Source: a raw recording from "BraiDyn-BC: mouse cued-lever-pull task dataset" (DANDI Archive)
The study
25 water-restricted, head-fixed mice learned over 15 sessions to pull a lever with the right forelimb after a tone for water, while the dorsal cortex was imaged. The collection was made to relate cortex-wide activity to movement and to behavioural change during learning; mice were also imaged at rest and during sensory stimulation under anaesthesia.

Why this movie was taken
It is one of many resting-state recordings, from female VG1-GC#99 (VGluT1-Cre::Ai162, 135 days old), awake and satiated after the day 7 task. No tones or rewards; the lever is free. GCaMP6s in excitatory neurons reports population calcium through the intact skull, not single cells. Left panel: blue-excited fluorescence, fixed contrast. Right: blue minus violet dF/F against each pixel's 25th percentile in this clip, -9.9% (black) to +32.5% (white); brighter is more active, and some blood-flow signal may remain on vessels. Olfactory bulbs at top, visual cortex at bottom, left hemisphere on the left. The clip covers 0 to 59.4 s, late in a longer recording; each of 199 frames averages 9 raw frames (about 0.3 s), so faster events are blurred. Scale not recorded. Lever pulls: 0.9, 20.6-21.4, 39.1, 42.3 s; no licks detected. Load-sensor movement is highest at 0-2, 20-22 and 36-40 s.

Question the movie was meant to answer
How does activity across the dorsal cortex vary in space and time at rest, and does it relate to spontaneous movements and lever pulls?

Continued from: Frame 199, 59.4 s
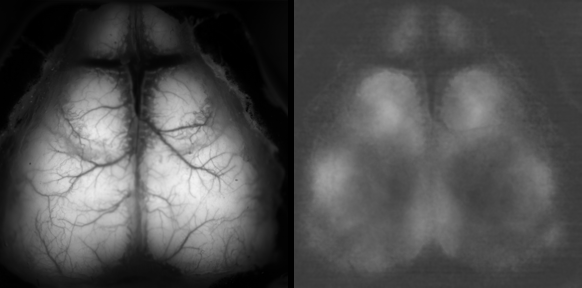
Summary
The dorsal cortex of this awake, sated mouse never settles. Its excitatory neurons rise and fall in largely mirror-image patterns (left-right correlation 0.90 or higher in each area measured), as shared thalamic, callosal or neuromodulatory drive could produce. Three waves (0.3-2.4, 18.9-22.5 and 36.3-41.1 s) accompany strong movement. The first two run from frontal to parietal to posterior visual cortex. The third starts in parietal and visual cortex, and lateral frontal and face areas join at 38.1 s, its peak and the clip's strongest activation. In all three the posterior visual margin fades last among cortical areas. Frontal and probable barrel areas then fall below reference, at 3.3, 22.5 and 41.1 s. The uncorrected fluorescence dips less, so firing probably drops but the blood correction exaggerates the depth; incoming blood is not supported.

Recovery varies: parietal cortex leads near 23 and 41.5 s, anterolateral frontal cortex at 3.6 s. Between waves, activity alternates between anterolateral frontal, medial frontal-lateral and parietal-visual patterns. Broad bilateral events also arise without pulls at 27.0-30.3, 44.1-45.3 and 58.2-58.5 s, and frontal troughs at 49.8 and 51.0 s. Medial frontal and lateral patches, probably whisker motor and barrel cortex, pair at 29.4, 49.2 and 59.4 s.

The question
The movie answers partly. Resting activity is bilateral, structured in space and changes within 0.3-1 s (3.6, 27.0, 30.6 s). Its relation to movement depends on area. Across 2-s periods, load-sensor movement goes with parietal (r = 0.85), posterior visual (0.74) and cortex-wide activity (0.65), but not with anterolateral frontal, medial frontal or probable barrel activity (-0.03 to 0.11). The cortical links rest on the four strongest-movement periods and nearly vanish without them. Three other resting mice in the collection show the cortex-wide link too (0.68-0.88). Movement is not required for strong activity: the plateau at 30.3 s averages 16% with below-average movement, equal to the first wave and above the second (11%). In other resting mice, large anterolateral frontal and lateral somatosensory fluctuations likewise occur during quiet (PMC10592480).

The link to pulls is weaker. The waves build before the pulls at 0.9, 20.6 and 39.1 s, whereas the 42.3 s pull brings only anterolateral frontal activity. Few movement episodes, unmeasured face and whisker movement, 0.3 s averaging and imperfect blood correction prevent separating cause, preparation and feedback.

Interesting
The olfactory bulbs are the region most tightly tied to body movement (r = 0.88 here; 0.64-0.76 in the three other mice). They stay bright while frontal cortex shuts down (40.2-41.1 s), are unmoved by its ignition at 27.0 s, and brighten with frontal and barrel cortex at 59.4 s. Sniffing is a likely link, since bulb population calcium follows it even without odour (PMC3610170) and rodents couple it to whisking (PMC4887653), but it was not measured. I am confident of the movement link, not its cause; recording respiration, or blocking nasal airflow, would test it.

Medial frontal and probable barrel patches stay weak inside the third wave (37.8-39.0 s), while surrounding cortex is at its most active. In other head-fixed mice, superficial whisker motor neurons hyperpolarise at whisking onset (PMC5196025). That could explain the weak frontal islands, and would make their bright pairing at rest less surely a sign of whisking. Confidence in the pattern is high, in the cause low; whisker video would test it.

Paired parietal islands stay low while surrounding cortex activates (27.0, 29.4 and 44.1-45.3 s), but fill at 58.5 s. The same region is among the most active during movement, so it may need movement or postural input. I am unsure of its area and mechanism; atlas alignment, sensory mapping and interneuron imaging or silencing would help.

A left parietal focus emerges after the waves (6.3, 22.8-23.4 and 41.7 s), although parietal activity during the first two was stronger on the right. Lateralised limb feedback or postural resetting is possible, but right-sided foci also occur (52.2 and 54.6 s). Confidence is low; more sessions, limb video and independent blood-volume imaging would test it.

